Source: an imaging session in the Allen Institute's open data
# Moving gratings turn down most inhibitory cells in the upper layers of visual cortex, and slow and fast motion do it differently

A strong visual stimulus is usually expected to recruit inhibitory neurons. In the primary visual cortex of this mouse it mostly did the reverse. Of 519 inhibitory neurons, two thirds were less active during a large, high-contrast grating than on a grey screen, and only one fifth were more active.

The obvious reading is that the excited minority inhibits the rest. Slow gratings fit that reading: the minority rose quickly, and the majority sank and stayed down. Fast gratings fit it less well. The majority fell faster than the minority rose, and began to recover as soon as the grating ended. A faint grating moving from front to back loosened the link from the other side. It drove the minority nearly as hard as a strong grating while leaving the majority, on average, untouched. Vision may therefore have more than one way to turn cortical interneurons down.

## The circuit and the experiment

Cortical inhibition comes from several families of interneurons. Parvalbumin (PV) cells inhibit the cell bodies of excitatory neurons. Somatostatin (SST) cells inhibit dendrites, and also most other kinds of interneuron. VIP cells mainly inhibit SST cells, and further families populate layer 1. Earlier work shows that SST cells favour large stimuli and VIP cells small ones (Dipoppa et al., 2018, Neuron), and that the two prefer high and low contrast respectively (Millman et al., 2020, eLife).

Here the calcium indicator jGCaMP8s was targeted to all inhibitory families at once, in one female mouse aged five and a half months. The families cannot be told apart in this recording, so every cell-type name given to a group below is a guess. Eight planes, each 400 µm square, were imaged 9.5 times a second at depths from 44 to 320 µm, roughly from layer 1 to the bottom of layer 2/3. Cells that might have appeared in two planes are counted once.

The mouse had no task and was free to run on a disc. For about an hour it watched 1,096 gratings drifting in eight directions, each lasting two seconds and followed by one second of grey. In some blocks contrast ranged from 5 to 80% at a drift rate of 1 Hz. In the others the drift rate ranged from 1 to 15 Hz at 80% contrast. Stripe width was fixed, so faster motion also meant faster flicker. On 24 blank trials the screen stayed grey, and six minutes of grey divided the session in half. Activity is given as percentage change in fluorescence (ΔF/F). Responses are differences from blank trials, in percentage points, with running speed allowed for.

## Most interneurons prefer an empty screen

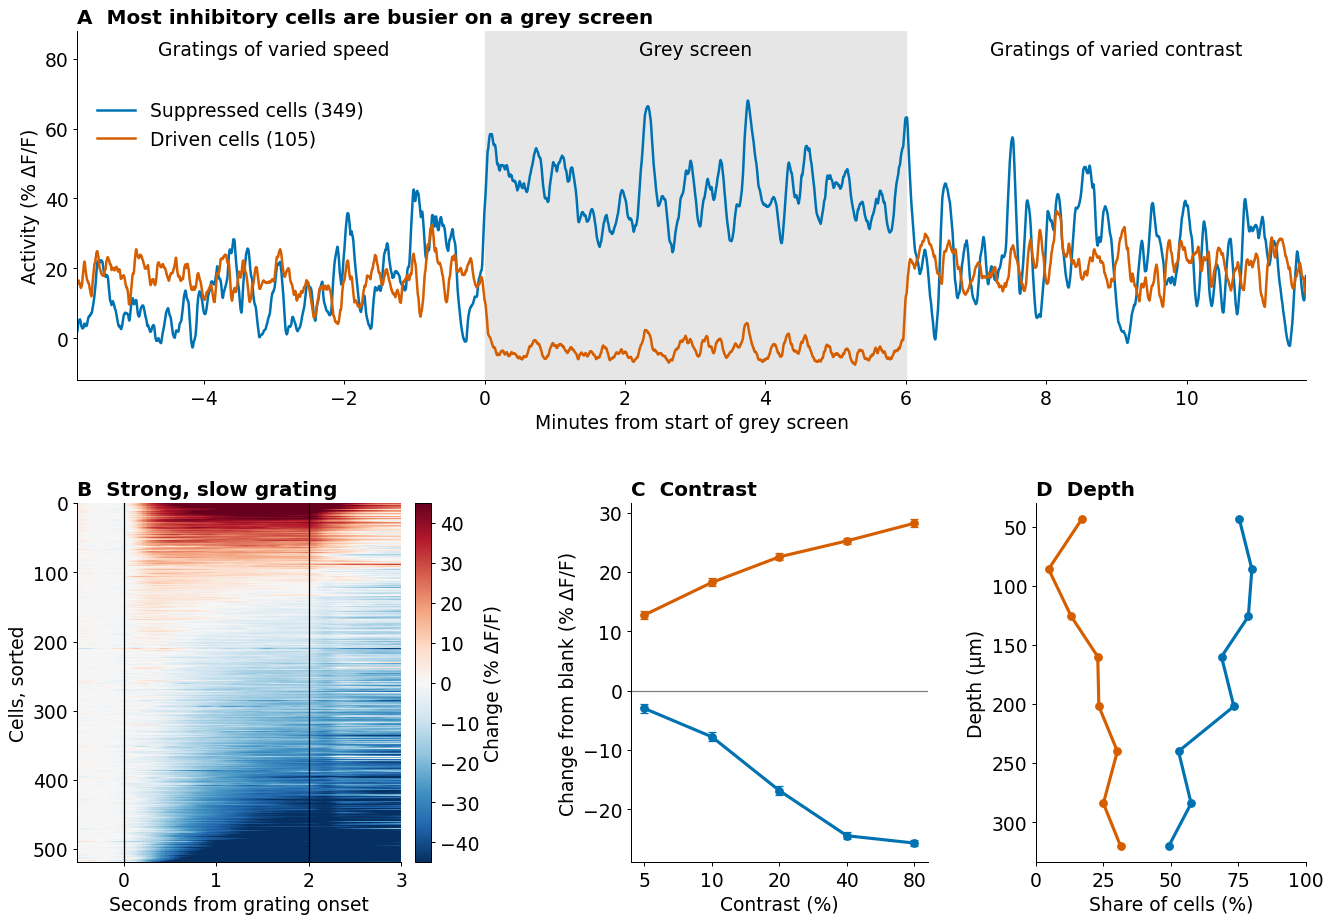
**1. Strong gratings suppress three cells for every one they excite.** An 80% grating drifting at 1 Hz lowered the activity of 349 cells (67%), by 24 points on average. About 9 points were an actual fall, and the rest was recovery from earlier gratings that a blank would have allowed. The grating raised the activity of 105 cells (20%), by 27 points. I call these the suppressed and the driven cells, although responses form a continuum (panel B). Of the cells in the two groups, 98% responded with the same sign in both halves of the session.

The groups differed in sensitivity (panel C; error bars throughout are standard errors across trials). Driven cells gave nearly half their full response at 5% contrast. Suppression was slight there, at 3 points, then grew to 8 points at 10% contrast and 17 at 20%, and levelled off at 40%. It was most widespread near the surface. It affected 78% of cells in the top two planes and 54% in the three deepest, while the driven share rose from 10% to 29% (panel D).

Slowing down cannot explain it, because the mouse ran faster during these gratings than during blanks, at 7.2 against 4.1 cm/s. Nor can stray light from the surrounding mesh of axons and dendrites, the neuropil, about two thirds of which is subtracted here. The suppressed share was 74% with none of that light removed and 61% with all of it removed. The neuropil itself dimmed around almost every cell, so the suppression is unlikely to be a quirk of which cell bodies were detected.

This balance is unusual. With half-second gratings up to 60° wide, Bugeon et al. (2022, Nature) found most interneuron families predominantly excited, and only the Sncg family uniformly suppressed. The gratings here lasted longer and, in this standard protocol, fill the screen. A probable mechanism is that such stimuli favour SST cells, which inhibit other interneurons and also the excitatory cells that feed them. A suppressed share of two thirds seems too large to consist of VIP cells alone.

**2. Grey sustains the majority, and the two groups are not always opposed.** When the gratings stopped, the suppressed cells rose within seconds and stayed up for all six minutes (panel A). They averaged 42% ΔF/F, against 19% in the neighbouring minutes of gratings, and 88% of them took part. The driven cells dropped from 19% to about their resting level. Running barely differed between these periods, at 5.0 and 5.5 cm/s. The high activity is therefore a lasting state and more than a brief rebound.

If the groups were locked in mutual inhibition, whatever raised one would lower the other. Across contrasts and directions their mean responses were indeed opposed, with a correlation of −0.64, partly because that is how the groups were defined. Across drift rates and directions, however, they moved together (+0.66), as they did from moment to moment on grey (+0.69). Removing all neuropil light cut the agreement on grey to about +0.3, and uncovered a weak opposition across repeats of the same grating (−0.3). More generally, similar grating preferences only weakly predicted which pairs of cells fluctuated together on grey (correlation 0.18). Probably a common input tied to arousal moves both groups, and the driven cells are too quiet on grey to push back.

## Slow and fast motion suppress in different ways

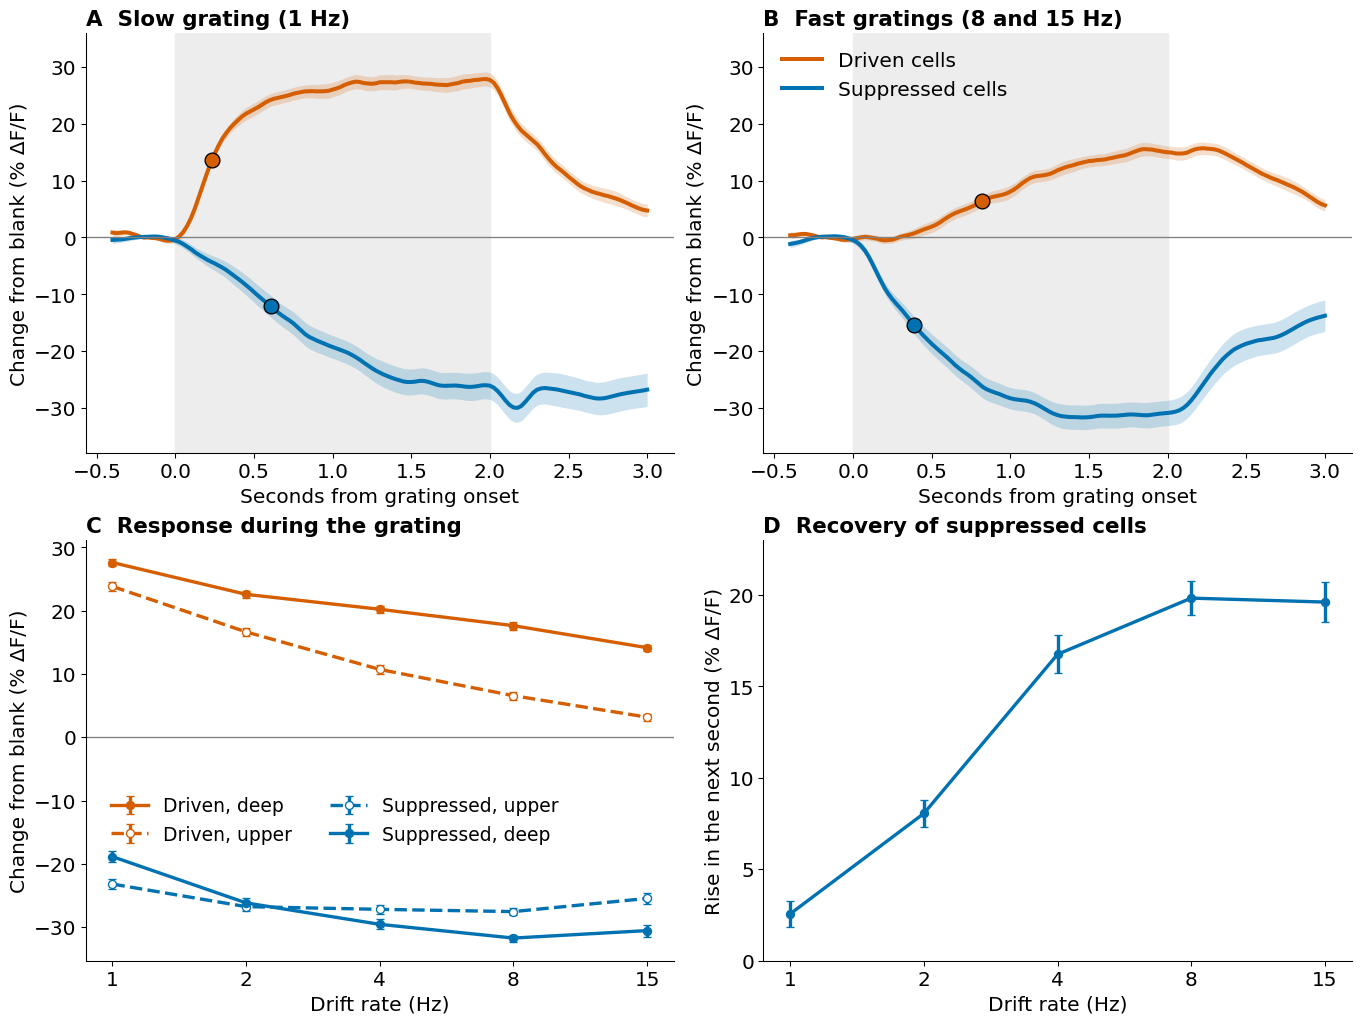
**3. The order of events reverses with speed.** With a 1 Hz grating, the driven cells reached half their response in 0.23 s and the suppressed cells in 0.61 s (dots in panel A). With gratings at 8 and 15 Hz, suppression reached its halfway point in 0.39 s, while the driven cells needed 0.82 s (panel B). The switch came between 2 and 4 Hz, or between 50 and 100 degrees of visual angle per second.

Calcium signals fall more slowly than they rise, so much of the lag of suppression with slow gratings could be due to the indicator. That same bias works against the result for fast gratings, which appeared in both halves of the session and at low and high running speeds. But fast gratings also dim the neuropil abruptly, which can mask an early rise. With all its light removed, suppression still led, though narrowly, at 0.44 against 0.61 s.

The sizes of the responses also parted company. From slow to fast gratings, the response of the driven cells shrank from 26 to 11 points, yet suppression deepened from 22 to 28 points. Between 0.15 and 0.4 s after a fast grating appeared, 323 cells were already suppressed. The driven group had by then risen at most 4 points, against 14 for a slow grating, so as a whole it is an unlikely cause of this early suppression. However, 26 cells, 20 of them in the three deepest planes, were excited that early, or 47 with all neuropil light removed. A small, powerful set of inhibitors remains possible, as do inhibitors lying below the imaged tissue.

**4. Suppression lingers after slow gratings and lifts quickly after fast ones.** Both kinds of grating left the suppressed cells at a similarly low level. In the following second of grey, the cells climbed 20 points after a fast grating, about halfway back to their level on blank trials, but only 2.5 points after a slow one (panel D). Recovery grew steeply between 1 and 4 Hz, the same range in which the order of events reversed. It was reliably greater after fast gratings in 301 of the 349 cells, and reliably smaller in 16.

The same cells, carrying the same indicator, recovered at such different rates that the indicator cannot be the cause. Differences in running and in starting level accounted for little of the gap. Slow and fast gratings were interleaved, which rules out gradual drift in the recording.

My guess is that two processes are at work. Slow gratings may recruit local inhibition that outlasts the stimulus, for instance through slow GABA-B receptors. Fast gratings may instead interrupt a steady excitation that returns as soon as the screen is uniform again. A grey screen is known to be an active stimulus for this pathway. It supports a rhythm near 60 Hz that the thalamus passes to cortex, and that rhythm weakens with contrast and strengthens with running (Saleem et al., 2017, Neuron). Many suppressed cells share this profile, although imaging cannot see the rhythm. An afterimage or adaptation left in the retina by slow gratings could also delay recovery, with no lasting cortical inhibition at all. The brief extra dip as a slow grating vanished (panel A) hints that its disappearance is itself a stimulus.

**5. Fast motion matters more with depth.** Driven cells in the upper planes, down to 202 µm, kept only 20% of their slow-grating response at 8 and 15 Hz. Those at 240 to 320 µm kept 58% (panel C). With all neuropil light removed the figures were 37% and 78%, so the gradient is firmer than either number.

The suppressed cells showed a matching gradient. In the upper planes, fast gratings suppressed them 1.1 times as much as slow ones. In the deep planes the factor was about 1.6. Both gradients appeared in each half of the session.

So the deep planes hold both the cells best excited by fast motion and the cells most selectively suppressed by it. Plausible causes are a different mix of families and closeness to layer 4, where most thalamic input arrives. The pairing also keeps alive the possibility that a few deep, fast cells suppress their neighbours. It is less able to explain the upper planes, where suppression was strong and few cells were excited early.

## Faint motion from the front

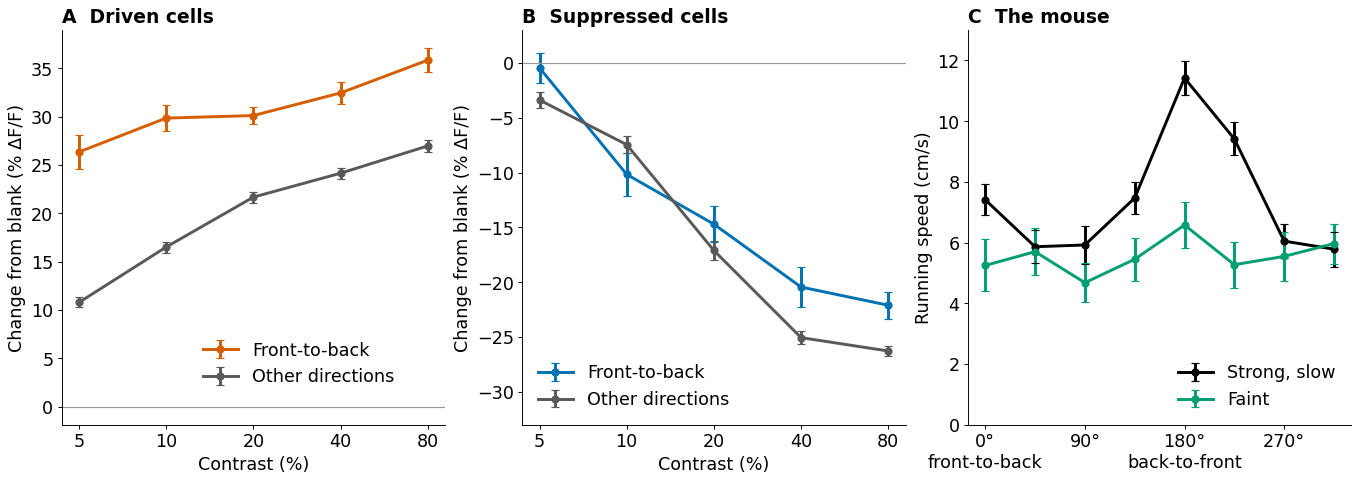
**6. One direction makes a 5% grating nearly as effective as a typical 80% grating.** A 5% grating moving from front to back, as the world does past a walking mouse, raised the driven cells by 26 points. The other seven directions averaged 11 points at that contrast, 22 at 20% and 27 at 80%, where front-to-back motion itself reached 36 (panel A). With all neuropil light removed, the faint grating matched the other directions at 20% contrast, so the right direction was worth at least a fourfold increase in contrast.

At 5% contrast, 81 of the 105 driven cells preferred this one direction, where chance would give the most popular direction about 36. At 80% contrast only 40 cells preferred it, so the population agreed most about direction when the stimulus was weakest. The faint front-to-back grating was shown only 14 times, but the bias was present in every plane and again at 10% contrast. The cells had been selected only for their response to strong gratings, and the mouse ran no faster for this direction when it was faint.

The suppressed group did not mirror this response (panel B). Its mean change for the faint front-to-back grating was close to zero, against a fall of 26 points for strong gratings. The average hides a split, since about 50 of these cells rose and about 50 fell, so direct excitation may have offset some inhibition. The driven cells were not uniform either. Seventeen of them, mostly deep, needed higher contrast, giving 8 points to the faint grating and 26 to strong ones. The average activity of the driven group thus does not set the suppression, but such a subset still could.

Millman et al. (2020) found a preference for faint front-to-back motion in VIP cells, which strong gratings suppress. The cells here that rose for faint motion and fell for strong gratings fit that description. SST cells in that study, imaged in layer 4, also leaned towards front-to-back motion but needed high contrast. The surprise here is how well faint motion drove cells that strong gratings excite. Either the driven group includes many cells other than SST cells, or SST cells respond to fainter stimuli when imaged in shallower layers with a more sensitive indicator. A bias this widely shared probably arrives through a common input, such as direction-selective thalamic cells or the local excitatory cells, in which that study found a weaker version of it.

## Running divides the cells along another line

The mouse itself responded to the opposite direction (panel C above). Strong, slow gratings moving from back to front raised its speed to 11.4 cm/s, against about 6 cm/s for vertical motion. Faint and fast gratings had no reliable directional effect. This resembles a reflex to keep pace with the scene, and it means that the stimulus best at moving the animal differed from the one best at exciting its driven interneurons.

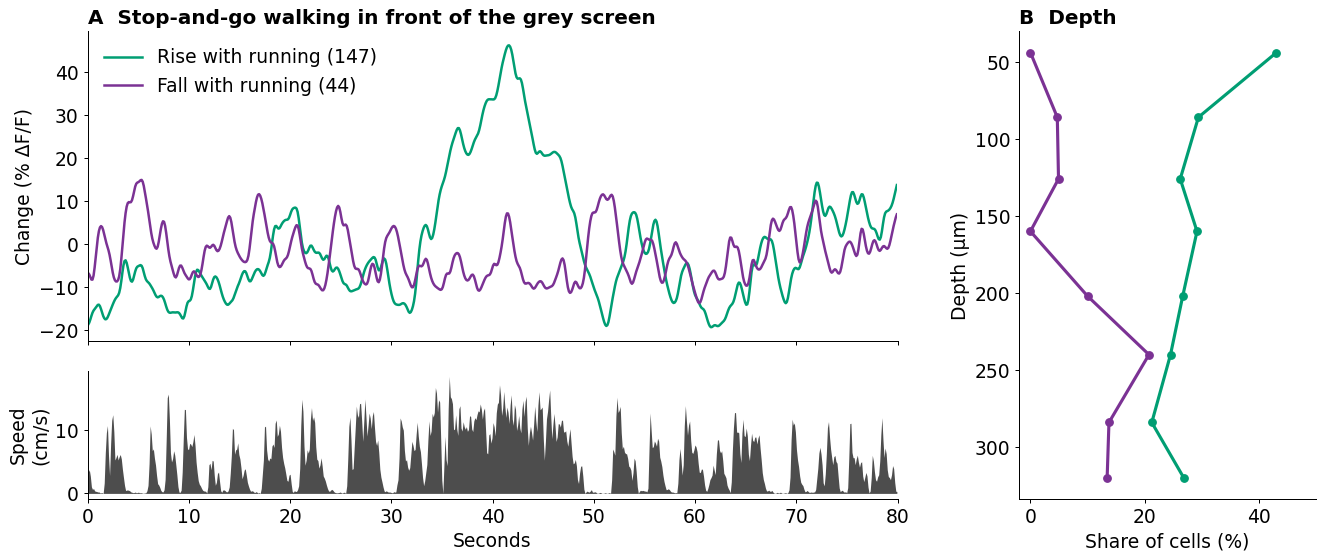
**7. Some cells follow sustained running, while a deeper set fills the pauses.** This mouse hardly rested. It moved 72% of the time, in bouts with a median length of 1.4 s, separated by pauses of about 0.7 s. On the grey screen, 147 cells (28%) clearly rose with running and 44 (8%) fell. In the stretch shown in panel A, the first set builds up through a long run, while the second tends to peak in the brief stops. Each cell's relation to running was similar in the two halves of the grey period (correlation 0.79 across cells).

Cells that fell with running made up 16% of the deep planes and 4% of the upper ones (panel B). Their signals lagged speed by about half a second. That suits a calcium response better than a mechanical shift of focus, although movement in depth was not measured. They may be PV cells, many of which running suppresses at depths shallower than 300 µm (Dipoppa et al., 2018). The cells that rose probably receive the cholinergic arousal signal known to excite VIP and layer 1 interneurons.

This division cut across the visual one. Of the cells that running excited, 113 were suppressed by gratings and 23 were driven. Vision and locomotion therefore pull many of the same interneurons in opposite directions, and vision usually wins. There was one striking exception, late in the session. For four gratings in a row, about 12 seconds, the suppressed cells stayed near 70% ΔF/F, where 5% was typical for such gratings and 12% was typical even during fast running. The episode began as the mouse broke into a run, and the driven cells kept responding to each grating, so a surge of arousal is likelier than a closed eye.

## What this adds up to

In this mouse, a patterned scene changed which interneurons were active. A large population, most dominant near the surface, was active on uniform grey and was often boosted by running. A smaller, deeper population took over when contrast appeared, and was especially sensitive to the direction of motion that walking produces. The hand-over did not behave like a single seesaw. Suppression could come early without much excitation, and excitation could come without net suppression.

These are observations from one session in one almost constantly moving animal, and they say nothing about learning or quiet rest. Calcium signals do not measure the inhibition that excitatory cells receive, and no pupil or eye-movement measurements were available. The logged grating times ran 20 seconds early and were realigned. The contrast, speed and direction of each trial were inferred from numbered conditions, so the name "front to back" rests on the usual convention for this protocol.

The two-process idea makes a testable prediction. Silencing SST cells should remove the lingering suppression that follows slow gratings, and spare most of the early suppression caused by fast ones.

